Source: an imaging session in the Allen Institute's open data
# Ten motor cortex neurons are made to announce water, but task-related cells wait for the spout

For ten minutes, a laser made ten neurons in a mouse's motor cortex fire together at unpredictable moments. Their activity pulled a water spout towards the mouth, and the mouse drank about a second later. Ten other neurons received the same kind of stimulation and earned nothing. The first group had been handed a nearly perfect advance notice of reward, written directly into the cortex.

There is little sign that the recorded cells used it. The bursts did not spread from one group to the other. The few neurons that cared about the task responded when the spout moved, and waited when the spout was late. After 45 rewards, the rewarded cells were not detectably more coupled than before. They were much dimmer and responded less, which could pass for plasticity, but the dimming had begun before the first reward.

## The cells and the experiment

Excitatory neurons in layer 2/3 of motor cortex receive sensory and long-range input, excite one another, and drive both local inhibitory cells and the deeper layers that carry cortical output. Other work shows that this layer can change quickly. When one of its neurons controls a reward spout, mice learn within minutes to change that neuron's activity, and the influence of local cells on one another shifts too (Daie and colleagues, 2026, preprint). This session poses a different question: what happens if the rewarded activity is imposed from outside?

The mouse was a seven-month-old female whose excitatory neurons carried both the calcium indicator GCaMP6m and the light-gated channel ChRmine. Twenty chosen cells in primary motor cortex, about 125 µm deep, were imaged 16.5 times a second. Responses below are changes in fluorescence as a percentage of each cell's resting brightness at the time.

The session had three parts. For about five minutes, the laser stimulated one recorded cell at a time, roughly every 0.64 s, possibly along with a few unrecorded ones. Then came the task, in which it stimulated groups of ten. Finally the single-cell survey was repeated for four minutes. In the task, each trial began with the spout withdrawing and a cue sounding. Activity in the rewarded group stepped the spout forward by 6 mm, and a lick then released water.

Stimulation was identified largely from the cells' own responses, and it agrees with the rig's tallies where they exist. Only 46 group bursts were logged, and the first 46 seen divided 29 to 17 between the groups, exactly as listed. In the first survey, every cell's count was within one of the logged count. The last block is listed as spontaneous activity but plainly contains the same stimulation. The twenty signals were also twenty separate cells: during the surveys, no two correlated above about 0.13.

## 1. The laser earned the water

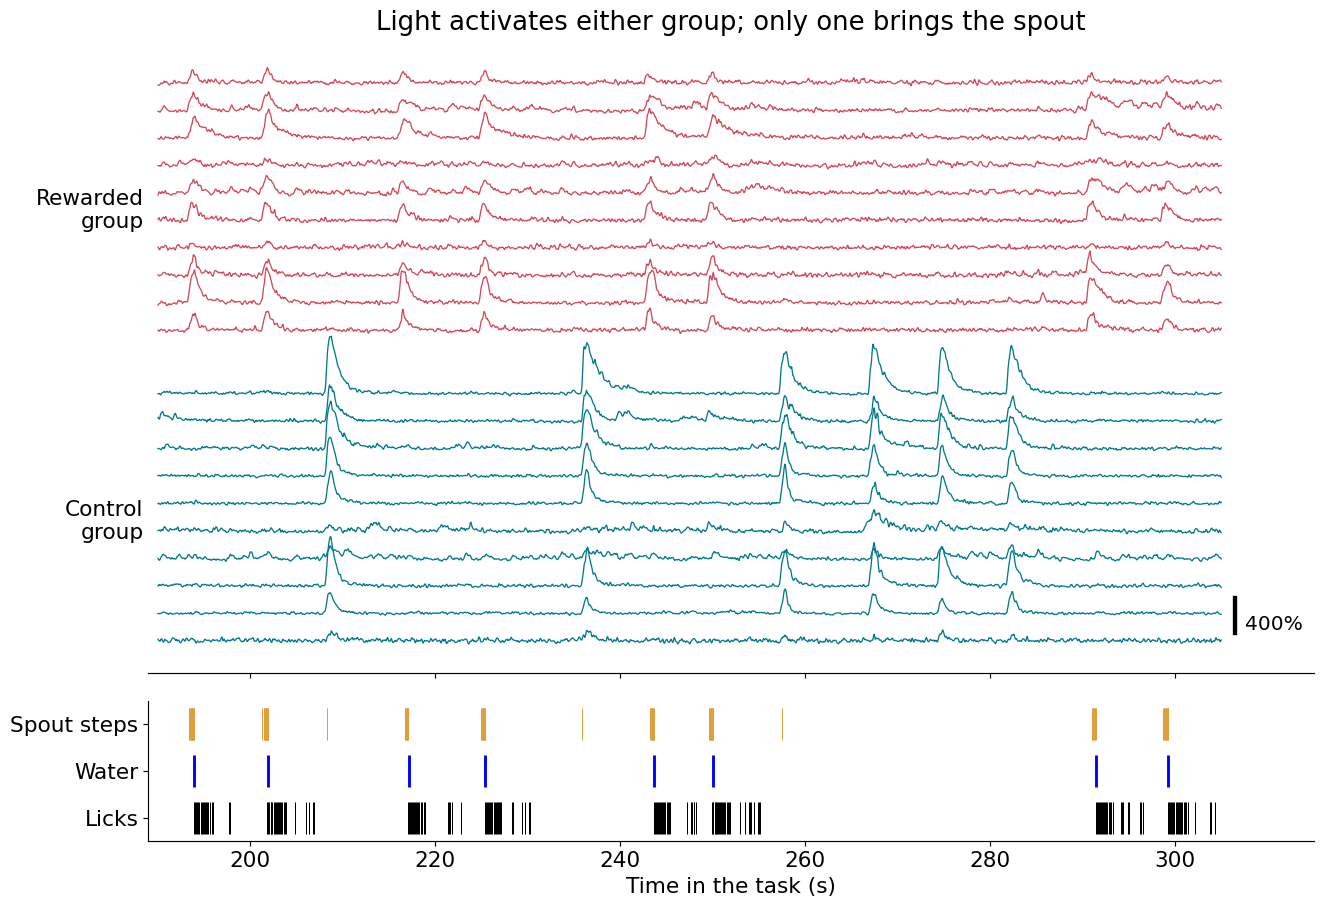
The figure shows about two minutes of the task, with one line per cell. Bursts came every 5 to 11 s, 50 in the rewarded group and 31 in the control group. All twenty cells responded to stimulation of their own group. Averaged over the rising phase of the burst, fluorescence increased by 120% in the rewarded group and 197% in the control group.

Every one of the 45 rewards, the first probably given by hand, followed a burst in the rewarded group, by a median of 1.0 s. Of 650 commands to step the spout forward, 641 fell within about three seconds of such a burst. A control burst produced at most one step, where about ten were needed. The rewarded cells never brought the spout in through their own activity, although the rig seems to have ignored them after each control burst until they were next stimulated.

The high success rate therefore says nothing about skill. The arrangement resembles Pavlovian conditioning, with a cortical burst in place of the bell. It also gave the cells little reason to change, since water came every 12 s on average whatever they did between bursts.

## 2. Task-related cells follow the spout, not the burst that predicts it

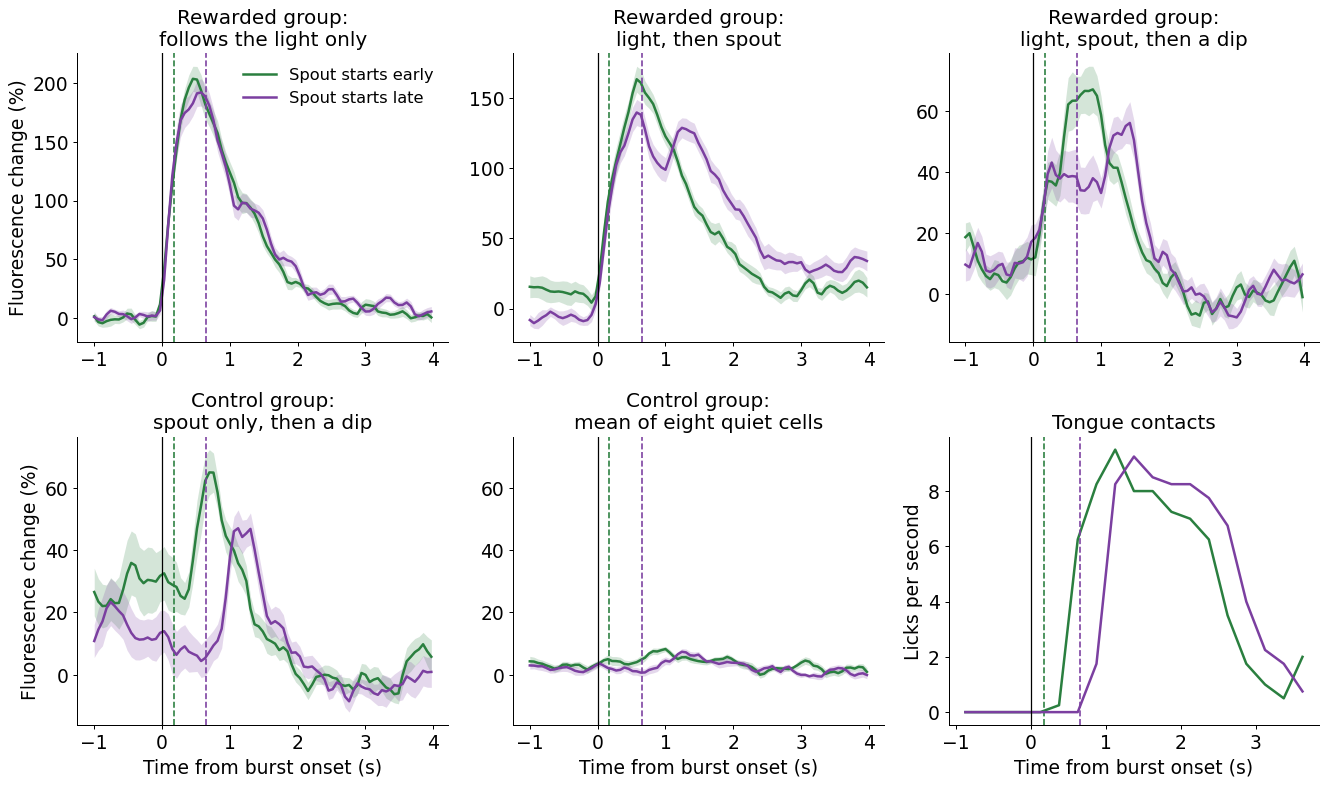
A quirk of the apparatus separated the burst from its consequence. When the previous burst had also been in the rewarded group, the spout started moving almost at once. When it had been in the control group, the spout lagged by roughly another half second, on all 18 occasions. The figure compares 16 trials with a median delay of 0.17 s and 16 with a delay of 0.65 s. Solid vertical lines mark the burst, dashed lines mark the start of spout movement, and shading shows standard errors.

Four of the twenty cells had a large component of activity that moved with the spout (each p ≤ 0.001 against shuffled trial labels). Three belonged to the rewarded group. On delayed trials they responded twice, first to the light and then, as a second peak or shoulder, to the approach. The natural response was thus added on top of the artificial one, and the two merged when the spout came promptly.

The fourth cell gives the cleanest view, because it belonged to the control group and was not being stimulated at that moment. Its fluorescence rose by about 35 to 40%, reaching half height 0.3 s after the spout began to move and at about the moment of first tongue contact. When the spout was delayed by 0.48 s, this response was delayed by 0.44 s (95% interval 0.34 to 0.52 s).

Had the cell come to treat the burst as a signal, it should have become active during the wait. Its change in that interval was −8%, with an uncertainty of ±12%, and no anticipation emerged in the later trials. In the other three, the light response would have hidden any.

This cell and one of the other three also responded at the start of a trial, when the spout withdrew and the cue sounded. They rose by 20 and 22% on the 22 trial starts that were clear of any stimulation. They are therefore not simply reward cells. A plausible source of their drive is sensory input from the moving spout, or the facial movements and arousal it provokes. Without video these cannot be separated. A general brightening of the tissue is an unlikely cause, since eight quiet control cells rose by only a few percent on average.

## 3. The mouse was ready for the spout; whether it felt the burst is unknown

The mouse was clearly engaged. Its first contact came a median of 0.42 s after the spout began to move. In 40 of 44 lick-triggered rewards, it collected the water within 0.13 s of the spout's arrival, about one cycle of its licking rhythm of eight per second. The tongue was probably already in motion as the spout came into range.

That alone does not reveal what started the licking, because licks at a distant spout go unrecorded. Four bursts came just before a trial ended, with the spout still parked within reach, but licks were recorded for only 0.2 to 1.5 s after each. Three were followed by no lick, and one by three. That is three licks in 3.3 s, against a background of about 1.5 per second at that stage of a trial.

Four brief events, all soon after a drink, cannot show whether the mouse noticed the burst. In barrel cortex, trained mice needed about 14 stimulated pyramidal cells to detect the activity, and performance saturated near 37 (Dalgleish and colleagues, 2020). Ten cells for ten minutes may have been too small a signal, especially beside a moving spout that predicted water just as well.

Motivation also waned. Licks in the four seconds after reward fell from a median of 17 to 8 over the last seven rewards, and the mouse ignored the final delivery of the spout. Satiety is the likely reason.

## 4. Natural activity belongs to a few cells, and three of them pause during drinking

Away from their own stimulation, the cells differed greatly. About seven of the twenty produced no detectable calcium transient in five and a half to seven minutes of the task. The laser drove them all, and some had shown transients in the first survey, when they were brighter. The five most active produced about 4 to 11 transients a minute. Four of these five were the cells that followed the spout.

Between 1.8 and 3 s after the spout started moving, as the licking bout ran on and wound down, three cells fell 12 to 21% below their level before the burst. The dip appeared in both halves of the task (p = 0.002 to 0.012 against shifted timings, without correction for testing twenty cells). Two were spout-following cells, which thus switched from excitation to quiet within two seconds. The third was the remaining member of the active five, and the dip was its only clear response to the task.

The other two spout-following cells behaved differently. One stayed about 20% above rest through the drink and beyond it. The other returned to rest, then rose by about 20% as the licking ended.

Brain motion increased during drinking, but only from about 0.2 to 0.4 µm sideways, and the eight quiet control cells changed by 3% or less. Movement in depth was not measured. The dips brought the three cells down to about their resting floor, as expected if ongoing firing had paused.

Most of the active five, then, marked the spout's approach and the start of licking more than the licking itself. One guess is that they lose their drive, or are inhibited, once brainstem circuits are sustaining the rhythm. The silent cells fit the sparse firing familiar in layer 2/3, although isolated spikes would have been missed here.

## 5. Imposed activity stays within its group, and reward does not detectably bind the group

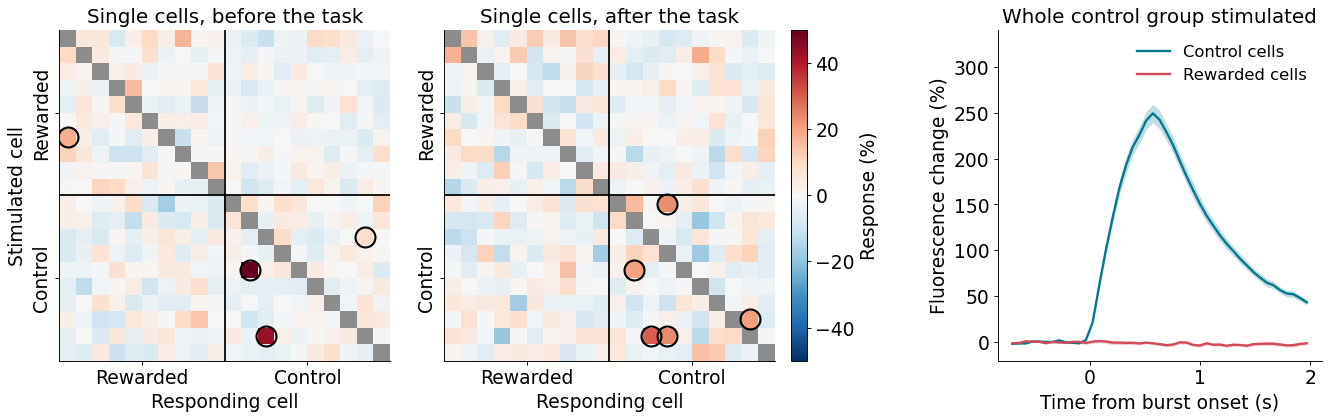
The right panel shows how sharply a burst was confined. While the control group rose by about 200% during the rising phase, the rewarded group changed by −0.6% (95% interval ±2.9%). In the opposite direction the change was +0.2% (±1.8%). No individual cell showed a significant early response to the other group.

The two grids show the single-cell surveys, with circles marking effects that survive correction for the many comparisons. Before the task, a stimulated cell rose by a median of 284%, yet only 4 of 380 directed pairs showed a clear effect on another cell. Afterwards there were five. All were positive, and all lay within a group. Weaker effects, visible once the decay of earlier responses is allowed for, roughly double these counts.

Two clear effects appeared in both surveys, and both were lopsided. Before the task, one cell raised its partner by 51% and received 4% in return. Another raised its partner by 43% and received 9%. They could be unusually strong synaptic connections. However, the partners rose within about a frame of the targets, so stray stimulation light or overlapping processes would explain them equally well.

Even before the task, responses within a group exceeded those between groups by 2.6 percentage points (p = 0.0008 against shuffled group membership). The simplest guess is that each group was a spatial cluster, although the cells' positions are not available. In motor cortex, stimulation is known to excite neighbours within about 60 µm on average and to have weaker, often inhibitory effects further away (Daie and colleagues, 2026). Visual cortex shows a similar pattern over shorter distances (Oldenburg and colleagues, 2024). No clear suppression between groups was seen here, but cells that are already silent have little calcium signal to lose.

Fifty joint activations, most followed by water, might have been expected to strengthen connections among the rewarded cells. No such change appeared. Their excess response to one another changed by −1.7 percentage points (95% interval ±2.8), much like the control group's −1.3. This argues against a large increase in coupling. It cannot exclude synaptic changes too small to evoke spikes, particularly as the rewarded cells had become harder to see and responded less to the light.

## 6. Cells rise in a stable order that probably reflects their response to light

Within a group burst, cells reached half their peak between 0.12 and 0.34 s after onset, and the typical cell peaked at about 0.6 s. The order was reproducible between the first and second halves of the task (rank correlation 0.84). Such a sequence could be mistaken for activity passing along a chain of neurons.

When stimulated alone, however, every cell reached half height within a span of about one imaging frame, and that order was unrelated to the order in the burst (0.03). With so little coupling between cells, the likelier explanation is that each accumulated spikes at its own pace under repeated light pulses.

Other traits did carry over. Cells that responded strongly alone also responded strongly in the group (rank correlation 0.80), and their ranking largely survived from the first survey to the last (0.71). Slowly decaying cells remained slow under both kinds of stimulation (0.69), with a median half-decay of a little over half a second. These stable signatures probably reflect each cell's amount of channel and indicator, its excitability and its calcium handling.

## 7. The rewarded cells faded, but the dimming began before any reward

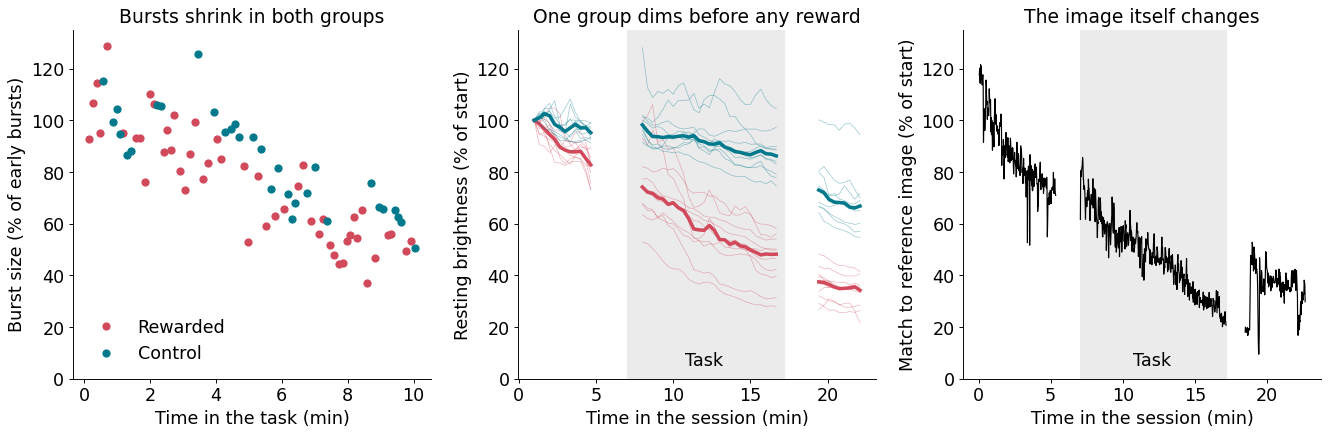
The largest change in the session was a loss of signal. Between the first two and a half minutes of the task and roughly the last three, the median rewarded cell's burst fell to 47% of its initial size, even relative to its falling resting brightness. The median control cell's fell to 50% (p = 0.73 for the difference). The group averages plotted on the left fell to 52 and 63%. Yet one control cell doubled its response and another gained nearly half.

Two measures did distinguish the groups. In the final survey, single-cell responses were 66% of their original size in the rewarded group and 96% in the control group (p = 0.04). Resting brightness at the end of the task was 48% of its starting value in the rewarded group and 86% in the control group. Taken alone, these results would suggest that rewarded activity depresses neurons.

For resting brightness, the timing contradicts that reading. By the end of the first survey, before any reward and after similar amounts of stimulation, the future rewarded cells had already dimmed to 81%, against 95% for the controls. Every one of the ten had dimmed more than every control cell. The gap in responses opened only later: both groups lost about a tenth between the halves of the first survey. It need not reflect reward either, because the rewarded cells ended far dimmer and had received 50 bursts against 31.

The image itself was also changing. Its match to a reference picture fell steadily, although sideways drift stayed within about 4 µm. Some 23 s into the last survey, the match abruptly more than doubled, as it might after refocusing. At that moment one of the two cells that had grown during the task lost half its response, while 12 of the 17 cells that could be compared gained.

A drift in focus, together with an uneven loss of light across the field, is the best guess, provided the groups lay in different places. It is not a complete account. The jump did not restore resting brightness, and a cell's gain at the jump did not track its earlier loss (rank correlation −0.16, from very few trials). Bleaching may contribute, as may desensitisation of the light-gated channel, which imaging light is known to promote in a different opsin (Russell and colleagues, 2026). True adaptation of the neurons remains possible, but it cannot be separated from these effects.

## What this circuit did

In this one mouse, superficial motor cortex held a few active neurons that marked the spout's movement or fell quiet during drinking, among others that rarely fired detectably. Either kind could be driven hard by light, with little measurable effect on most other recorded cells. Making that activity predict water did not, within ten minutes, produce detectable anticipation or a more tightly coupled group.

The contrast with rapid learning in self-driven versions of the task suggests a hypothesis. Reward may need to follow activity that the brain generated through its own inputs, so that there are recently active synapses to strengthen. Light bypasses those inputs. More simply, this mouse had little to gain by learning. Twenty selected cells, a fading image and an unknown training history cannot decide between these, and longer pairing or a larger group might give a different result.

